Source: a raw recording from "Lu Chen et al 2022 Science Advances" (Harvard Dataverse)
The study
Six awake, head-fixed mice were each imaged with a miniscope and a behaviour camera in six sessions: air, heat or von Frey filament stimuli to the face, with whiskers intact or trimmed off. The authors' code scores stimuli, whisking and wiping.

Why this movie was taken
It is one recording of that set: C57 mouse c2h4 on a wheel, whiskers intact, innocuous hand-delivered air puffs (up to 1 s) to the whisker pad every 20-30 s. Stimulus times were not deposited; the tool or a fingertip may enter the camera view. One-photon imaging of synapsin-GCaMP6f, layer 2/3 barrel cortex around the C2 barrel. Large left panel: smoothed local dF/F, broad background changes subtracted (brighter = more calcium; black = each pixel's 30th percentile, white = +8.0%); vessel outlines there can come from motion or blood volume. Top right: raw fluorescence, same field, half size. Bottom right: mouse camera; whisk cycles not resolved. Brain panels rigidly motion-corrected, contrast fixed. 160 frames, 0.2 s each (mean of 4 at 20 Hz), 117.0-149.0 s of an 11-min recording. Camera sync is approximate; sub-second lags are unreliable. Pixel size unknown. The excerpt was not chosen for its content and may be uneventful.

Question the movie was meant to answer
Does calcium activity in this field change during the excerpt, where and when, and does any change accompany visible stimulation or movement of the mouse?

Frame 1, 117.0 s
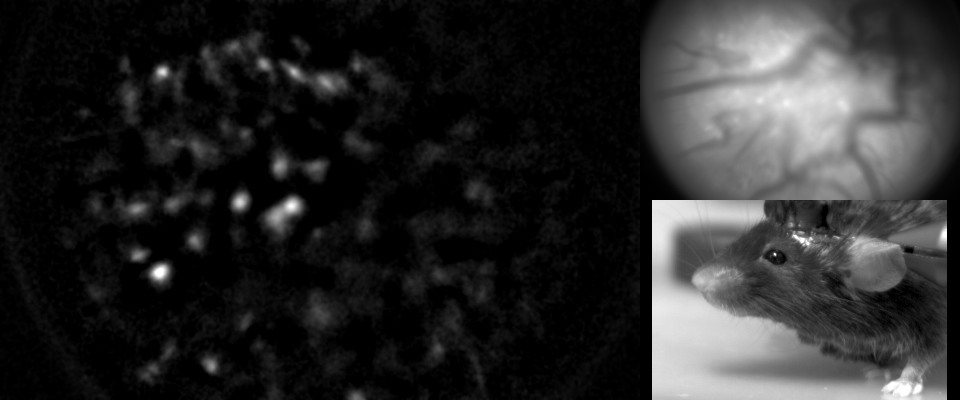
Layer 2/3 neurons of the barrel cortex are sparsely active in a mouse that is not visibly being stimulated. A few compact, soma-sized sources, mostly in one half of the field, stand well above their own low baselines, while most of the tissue stays near baseline. The mouse has its eye open and a forepaw down, and no tool or fingertip is in view, so this looks like ongoing activity, though one frame cannot exclude the tail of an earlier response.

Whisker deflection excites trigeminal afferents, whose signals pass through brainstem and thalamus to layer 4 barrels and then to layer 2/3. Spikes there open voltage-gated calcium channels; GCaMP6f binds the calcium that enters and brightens, then dims over several hundred milliseconds as calcium is cleared. Synapsin drives expression in neurons generally, so excitatory and inhibitory cells are not distinguished. In other studies layer 2/3 fires sparsely, and whisking, locomotion and arousal also change its activity.

The puffs test whether innocuous touch recruits cells beyond this background. A puff deflects many whiskers, so recruitment could be broad. Fainter patches may be out-of-focus cells or neuropil, and the elongated sources near the large surface vessel could partly reflect vessel motion or blood volume.

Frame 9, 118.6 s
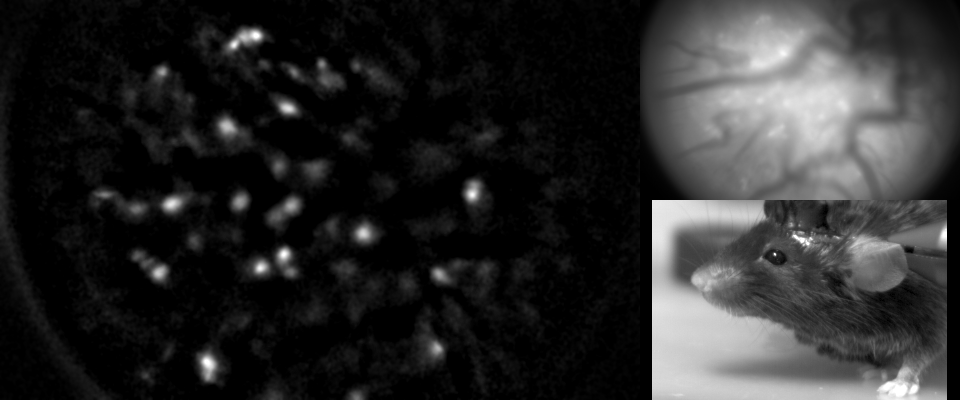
The active ensemble turns over: a new set of layer 2/3 neurons enters while the earlier one fades, as the mouse makes a small movement. Between 117.2 and 117.6 s, several dim or silent sources start brightening in the centre, near the large vessel and in the previously quiet half of the field, while the snout, lower face and forepaw blur. Another, near the field's lower edge, brightens sharply around 118.0 s. Meanwhile the initially bright cells, including the central pair, decline gradually, consistent with reduced firing and calcium clearance.

Many risers keep climbing until 118.4-118.6 s. GCaMP6f usually peaks within a few hundred milliseconds of a brief burst, so they are probably firing repeatedly. Because compact sources rise in place while neighbours fall, tissue motion or blood volume is an unlikely general cause.

The clustered onsets suggest shared drive. No tool appears, and the movement makes motor-related input, whisker reafference or arousal likely sources; in awake mice, small facial and body movements drive much of the ongoing neural fluctuation [PMC8802326]. The order of movement and firing is unresolved, so spontaneous activity or an off-camera puff remains possible.

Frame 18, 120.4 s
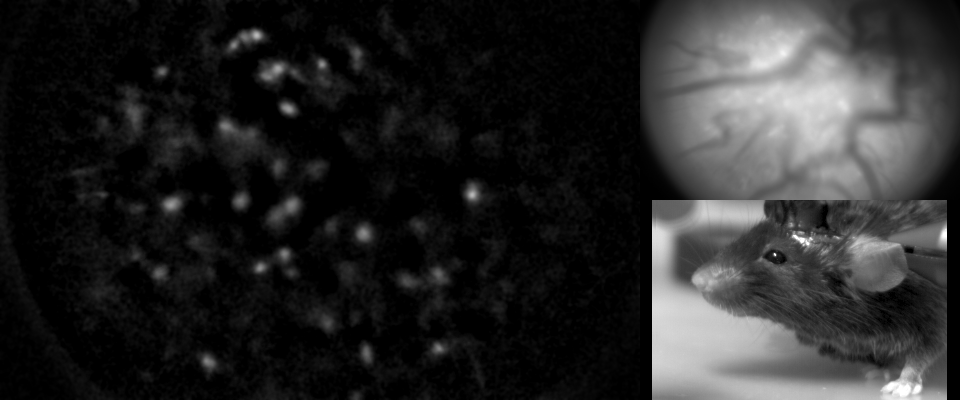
The neurons recruited around 118 s are now winding down together, with few replacements. From 118.6 to 120.4 s most of the compact sources, including the cell near the lower edge and the pair below centre, dim steadily in place without a second common peak. Firing has probably fallen, letting pumps and buffers clear calcium. Many cells remain visible after 1.8 s, longer than GCaMP6f usually takes to decay after a brief burst; residual firing could do this, but the smooth, shared decline would also fit slow clearance after strong firing or in strongly expressing cells.

A few cells go the other way: one near the lower edge brightens by about 119.8 s, and a small cluster near the upper edge emerges at 119.8-120.2 s and strengthens by 120.4 s. A diffuse patch that swells around 119.0-119.4 s is more likely neuropil or out-of-focus cells.

At 120.2-120.4 s a blurred, rounded object enters above and ahead of the snout, probably the experimenter's fingertip or puffer. The mouse keeps its posture, and no broad cortical response is visible yet. The late cluster started about when the object appeared or slightly earlier, so it cannot be assigned to a puff.

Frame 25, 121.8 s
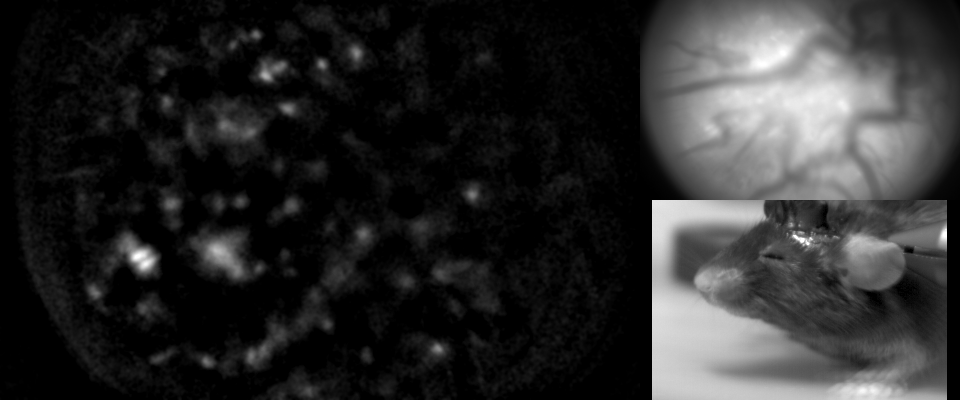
The whole barrel-cortex field brightens as the puff probably lands. Raw fluorescence climbs by nearly a tenth between 121.0 and 121.6 s over tissue and vessels alike, and most, about 14%, in the part of the field holding a growing patch; the dF/F view subtracts most of this broad component. The fingertip or puffer is beside the snout at 120.8-121.4 s, and at 121.2 s the eye shuts while the snout and forepaw blur, as expected if air hit the face, although no airflow is visible. Neuropil and out-of-focus cells probably supply most of the rise. A focus shift could add to it, although the smaller movement near 117.4 s brought only about 2%.

On top of this, a broad patch below the large vessel and a compact neighbouring group brighten locally and keep growing through 121.8 s, while most of the earlier ensemble keeps fading. The patch is wider than one soma, so it probably combines several cells with neuropil. It was already faintly visible at 121.0 s, too early to resolve the order given the approximate synchronization. The focal pattern fits shared whisker input, but movement, arousal or reafferent whisking could contribute.

Movement may also explain the brighter field rim and the late band along a lower vessel; the compact group's stripes could be separate cells or vessel shadow.

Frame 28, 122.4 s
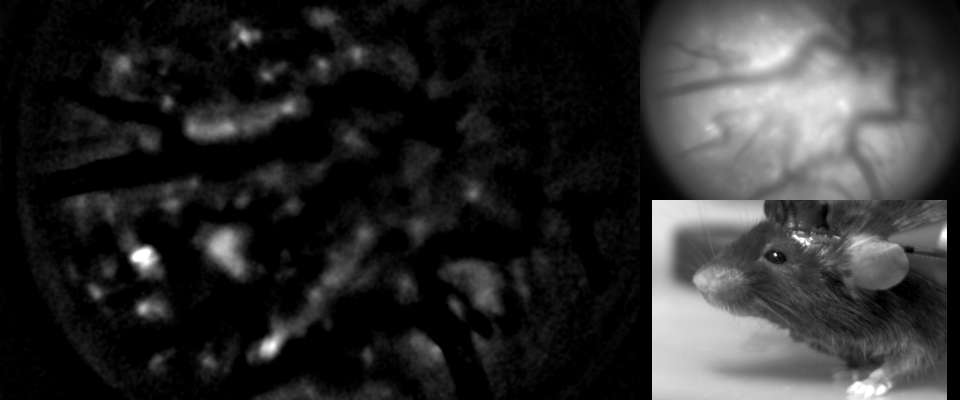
Local activity in the barrel cortex persists after the probable puff, and a vascular change follows the field-wide rise. The broad patch and its compact neighbour stay bright through 122.4 s, about a second after the blink began, suggesting continued firing beyond a single brief burst. A few other compact sources, including one at the end of the lower band, also strengthen, while part of the upper-edge cluster fades.

From 122.0 s, and sharply by 122.2-122.4 s, the surface vessels darken against the tissue along them. Raw fluorescence is falling everywhere from its 121.6 s peak, but the vessels, which had brightened equally, fall faster: by 122.4 s they are back at their pre-puff level while the tissue is still about 4% above it. A neuropil rise alone does not explain this, so dilation with more light-absorbing blood is likelier; in other cortical imaging, blood vessels act as such variable occluders [PMC12119086]. Slight brain motion could still shape the edges, so the elongated vessel-side bands are not secure evidence of neurons.

The eye has reopened by 122.0 s, so its closure was a blink of under a second, supporting a puff. The forelimb movements that began with the blink continue to about 122.2 s, so movement and arousal accompany this response from its start.

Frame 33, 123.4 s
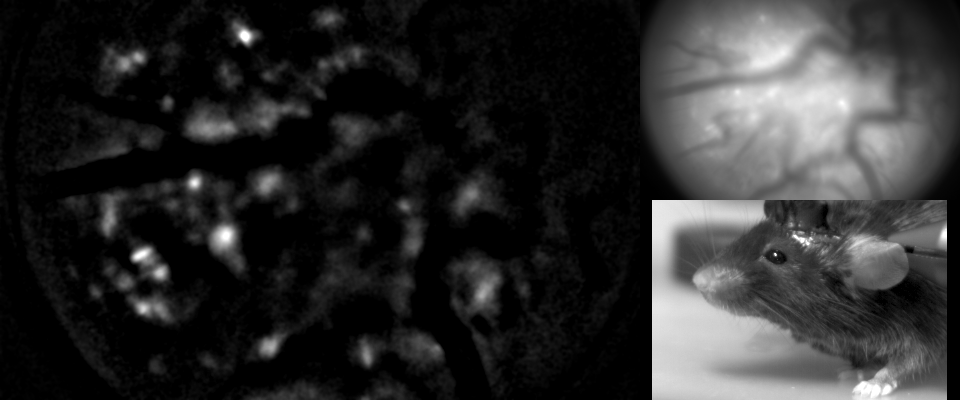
Barrel-cortex activity sharpens from a local patch to individual neurons while the surface vessels reach their darkest point. The broad patch below the large vessel sharpens by 122.8-123.0 s into a soma-sized source with a fading tail, as expected if one neuron keeps firing while surrounding neuropil or deeper cells quieten. Raw vessel fluorescence bottoms out at about 122.8 s, some 3% below its pre-puff level, while tissue holds 3-4% above. Reaching this minimum about 1.6 s after the blink, as the mouse comes to rest, fits vessel dilation following neural activity better than ongoing stepping.

In the neighbouring compact group, the first source slowly dims while a second brightens from 122.6 to about 123.0 s and others join below it. These different time courses favour separate cells over a single source cut by a vessel shadow. A small source beside the large vessel and a few elsewhere, including near the upper edge, also climb to 123.4 s.

The oblique lower band fades, but its compact end persists more dimly, so the band was probably neuropil or a blood-volume or motion effect beside a real cell.

The late risers start about a second or more after the probable puff, too late for a direct touch volley. Lingering arousal, unresolved whisking or recurrent activity are likelier drivers.

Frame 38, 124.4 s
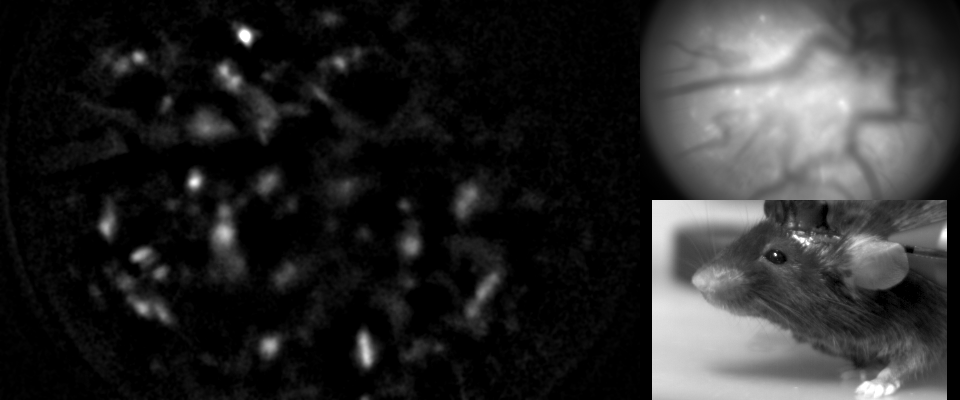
The diffuse, vessel-linked component of the response is ending, while selected layer 2/3 neurons stay active on their own schedules. From 123.8 s the dark outlines of the large surface vessel and the branch near the lower edge shrink, and by 124.4 s they are mostly gone, along with much of the glow beside them. In raw fluorescence the vessels regain 2-3% while the tissue slips by only about 1%, so blood volume returning toward baseline fits better than falling neuropil calcium alone.

The large soma below the vessel and the compact group both dim gradually, consistent with less firing and calcium clearance. In contrast, the upper-edge cell and the small vessel-side source remain bright, and a source near the lower edge climbs until about 124.2 s. A broad patch beyond the branch condenses into a narrow streak, perhaps one or more cells emerging from fading haze, though vessel shadow may shape it.

The mouse stands still with no tool in view, so this persistence needs no new puff or stepping; unresolved whisking, arousal or local recurrent activity could sustain it.

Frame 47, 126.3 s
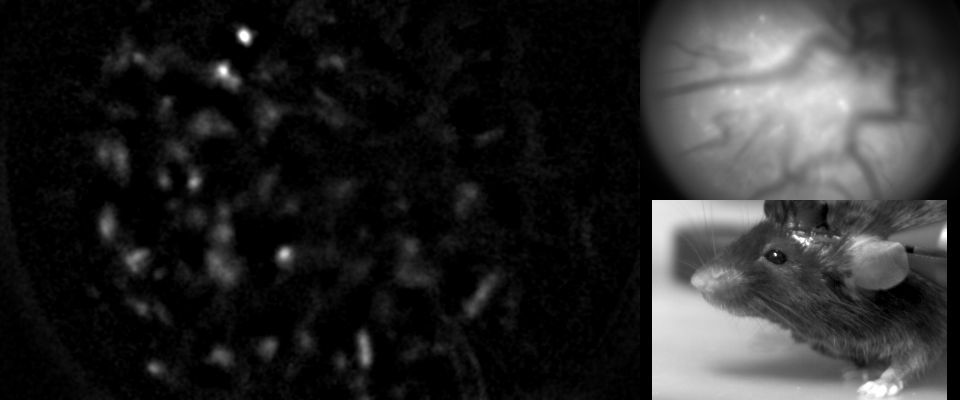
Barrel cortex is returning to asynchronous, sparse activity: the population left from the probable puff quietens while single neurons join one at a time. The large soma below the vessel, the compact group and the vessel-side cell dim gradually to 126.3 s, consistent with falling firing and calcium clearance, and the remaining glow along the large vessel mostly fades.

Against this decline, a cell next to the bright upper-edge neuron completes a slow climb already under way at 124.4 s and stays bright from about 125.3 s. A compact source right of the large soma appears by 125.1 s, peaks around 125.9 s and begins to dim. A weaker neighbour of the vessel-side cell also appears by 125.5 s but soon fades, and small sources near the lower edge follow. The diffuse patch below the large soma regrows as that soma dims, so it probably includes a different cell or neuropil.

The newer onsets come about four seconds after the probable puff, too late for direct touch, but they closely follow a movement of the snout, ear and forepaw at 124.6-125.1 s. Movement-related input, arousal or unresolved whisking could therefore have recruited them; ongoing cortical activity remains possible. The upper-edge cell's persistence suggests repeated firing.

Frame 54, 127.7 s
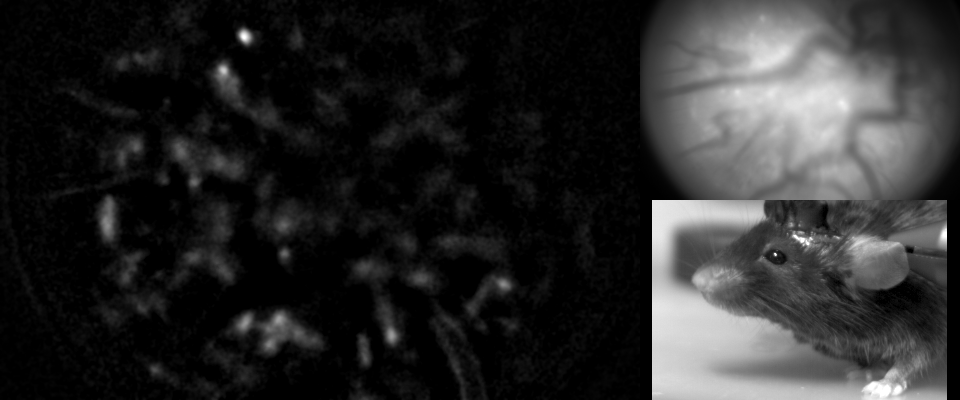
Barrel cortex is recruiting a new local ensemble as the preceding one fades. Near the lower edge, where only weak separate sources glowed, a cluster starts to form around 127.1 s and brightens quickly through 127.7 s, with at least three compact peaks joined by haze. These are probably several neighbouring cells firing within a shared, active neuropil. A compact source nearby, at the end of a faint band, builds more slowly from 126.7 s.

Meanwhile the source right of the large soma's former position dims steadily in place, as does the patch below that soma, consistent with calcium clearance. The upper-edge neuron stays bright, while diffuse signal spreads beside its neighbour.

Thin outlines along the surface vessels also strengthen, so slight brain motion or a blood-volume change may shape the bands, but neither readily explains the local cluster. With no tool in view and the mouse nearly still, this is not demonstrably touch-evoked; spontaneous activity, arousal or unresolved whisking could drive it.

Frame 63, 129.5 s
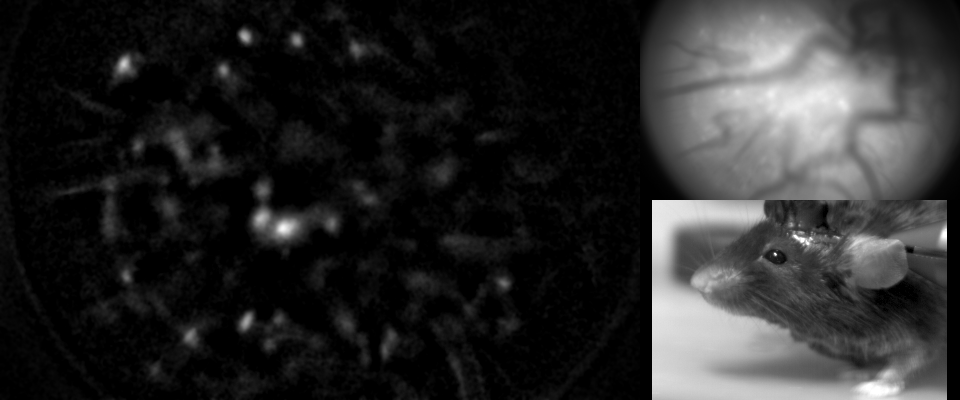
Barrel cortex shifts its activity from the lower-edge ensemble to a new central group of neurons. From a dim central patch, a main source brightens by 128.3 s. Neighbours beside and above it become distinct by 128.7 s, and the main source is brightest at 129.5 s. The separate peaks favour several cells over one large source, with the haze around them probably neuropil or deeper cells. The continued climb suggests repeated firing, perhaps through shared input or local excitation.

Two more soma-sized sources near the upper edge brighten by 128.3 s, so recruitment is not confined to the centre. The lower-edge cluster loses its haze first, while one cell outlasts its neighbours, peaking around 128.3-128.7 s before dimming. That supports separate cells embedded in neuropil.

The mouse shifts its snout, ear and forelimb at 127.9-128.5 s, alongside these onsets, and moves again at about 129.3 s. No tool is visible, so a seen puff did not start this recruitment, but movement, whisking or arousal plausibly contributed. The central haze was already present by 127.7 s, so ongoing activity may have begun it.

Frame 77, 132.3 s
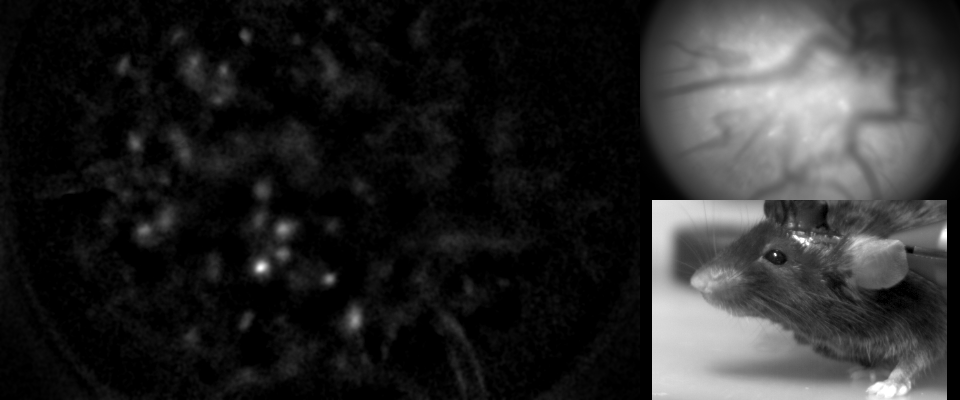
Activity in the central ensemble passes to different neurons as its first members go quiet. The main cell peaks around 129.9 s and dims sharply by 130.9 s, while the cell above it fades more slowly. Just below, one new soma-sized source appears by 130.9 s. A second strengthens by 131.3 s and is brightest around 131.9 s, and another joins farther out by 132.3 s. The older cells dim in place, so this is sequential recruitment rather than tissue drift. Steps of several hundred milliseconds are far slower than synaptic conduction between neighbours, so shared fluctuating input or slow recurrent activity is likelier than a simple relay.

The long-active upper-edge neurons also fade, as expected if repeated firing ends and calcium is cleared. A cell near the lower edge brightens by 131.9 s.

The forepaw is planted by 129.9 s and no tool appears, so neither a visible puff nor ongoing stepping explains the later onsets; arousal or unresolved whisking could. The vessel outlines strengthen at 131.3-131.9 s, then weaken, probably reflecting slight motion or blood volume.

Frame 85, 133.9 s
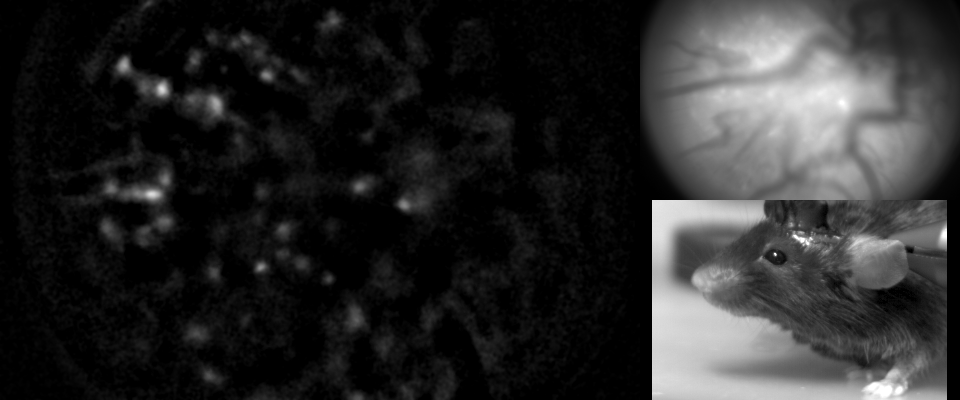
Barrel cortex hands its activity from the central ensemble to neurons toward one side of the field, in two steps. By 132.9 s, a compact source and its weaker neighbour brighten beside the far end of the large vessel, and another cell rises right of centre. The upper-edge chain builds slowly, then strengthens clearly by 133.7-133.9 s, when a second cell right of centre also appears and stands out in raw fluorescence. Meanwhile, the brightest central neuron dims steadily in place, consistent with reduced firing and calcium clearance.

Staggered onsets in separate places fit shifting or uneven input better than one synchronous touch volley. Vessel and rim outlines strengthen around 133.7-133.9 s, so slight motion or blood volume may exaggerate the late, elongated shapes; the earlier compact onsets are harder to explain that way.

The two steps differ in behaviour. The mouse is still through 132.9 s, so the first needs no visible movement. From 133.1 s its snout and chest shift and a forelimb lifts by 133.7 s, while raw fluorescence across the field rises by about 4%. Movement, whisking or arousal is therefore a plausible driver of the second step; no tool is visible.

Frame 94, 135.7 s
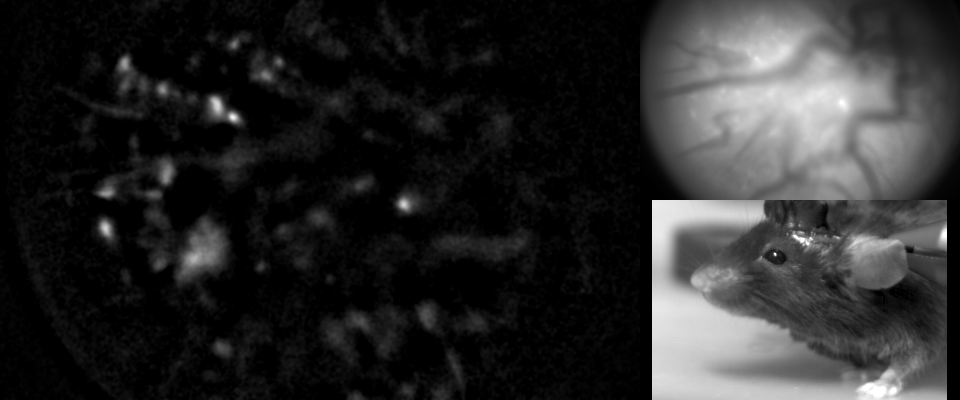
Barrel cortex now combines a growing local pool of activity with cell-by-cell turnover. Between the fading central ensemble and the group beside the vessel's far end, a soft patch appears by 134.3 s, then spreads and brightens through 135.7 s. It becomes several times wider than the compact sources and lacks a sharp peak, so it probably sums calcium in neuropil and out-of-focus cells. The slow climb suggests sustained local input or recurrent firing rather than one brief volley.

Neurons around it follow separate courses. A middle cell in the upper-edge chain dims after 134.3 s, while a small source at the chain's inner end becomes distinct by 135.1 s and keeps brightening. A cell beside the vessel group strengthens by 134.7 s as its bar-shaped neighbour fades, and the second cell right of centre stays bright, suggesting repeated firing.

Faint streaks at 135.5-135.7 s may reflect motion or blood volume, but the patch began earlier. It starts within about half a second of the forelimb movement that ends near 133.9 s and grows while the mouse is nearly still; the snout and forepaw shift again only at 135.5-135.7 s. Lingering movement-related drive, arousal, unresolved whisking or ongoing activity could sustain it, with no tool visible.

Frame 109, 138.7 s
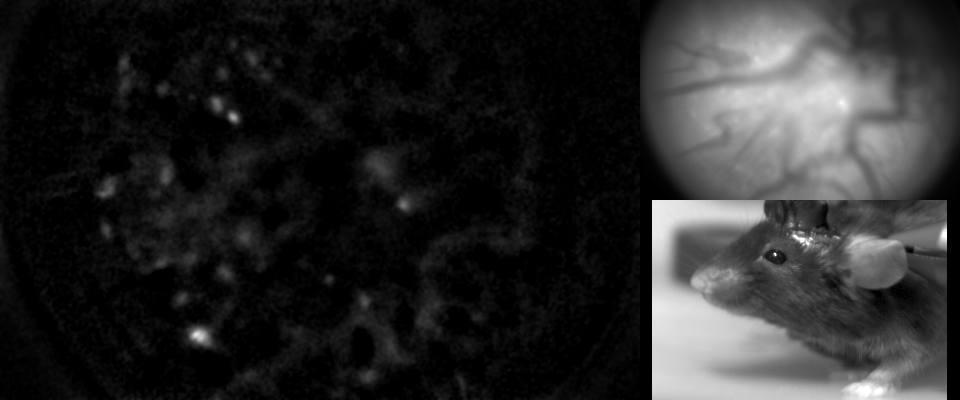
Barrel cortex ends its local pool of activity and returns to scattered, cell-by-cell recruitment. The broad patch fades from 136.3 s and is gone by about 137.7 s, while the upper-edge chain and the group beside the vessel's far end dim more gradually, consistent with waning shared input and calcium clearance. As the patch recedes, a soma-sized source at its margin becomes distinct by 136.7 s, peaks around 137.7 s and dims. A neuron near the lower edge, weak earlier, re-brightens by 137.7 s and is brightest at 138.3-138.7 s, so it has probably resumed firing. A softer source also appears beside the persistent cell right of centre at 138.3 s.

Bright bands at 137.7-138.3 s largely follow the vessels themselves, opposite to the vessel darkening near 122 s. In raw fluorescence the vessels gain about 3% between 136.7 and 137.7 s and the tissue about half as much, so falling surrounding fluorescence is not the reason. Less light-absorbing blood or slight motion could cause the bands; neuronal firing inside vessels cannot.

The clear forepaw shift comes at 138.7 s, after these onsets, and no tool is visible, so ongoing activity, arousal or unresolved whisking remain likelier.

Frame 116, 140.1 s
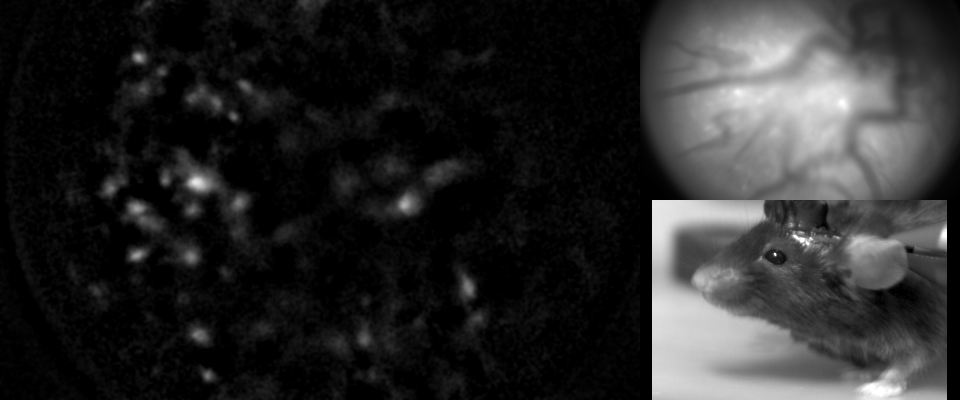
Barrel cortex recruits one of its largest clusters of neurons since the probable puff as the mouse moves. A soma-sized source in the half of the field crossed by the large vessel starts by 138.9 s, peaks around 139.3-139.5 s and then dims. By 139.5 s at least half a dozen neighbours have joined it, and the strongest, just beside the large vessel, climbs to 140.1 s and becomes visible in raw fluorescence. These different peak times within a shared onset suggest common drive to cells that fire for different durations.

Recruitment reaches beyond this cluster: the upper-edge group broadens, the cell right of centre brightens again with an oblique band, and a source near the lower branch emerges by 139.7 s. The lower-edge neuron meanwhile dims, arguing against a general optical brightening, though the band may include vessel or motion effects.

The snout, chest and forepaw shift at 138.7-139.1 s, alongside or just before these onsets, and raw fluorescence then rises by about 3% across the field. Movement or arousal is therefore a plausible driver. The whiskers can be seen above the snout, as in other still frames, so their visibility does not show whisking; no tool appears, and the order remains unresolved.

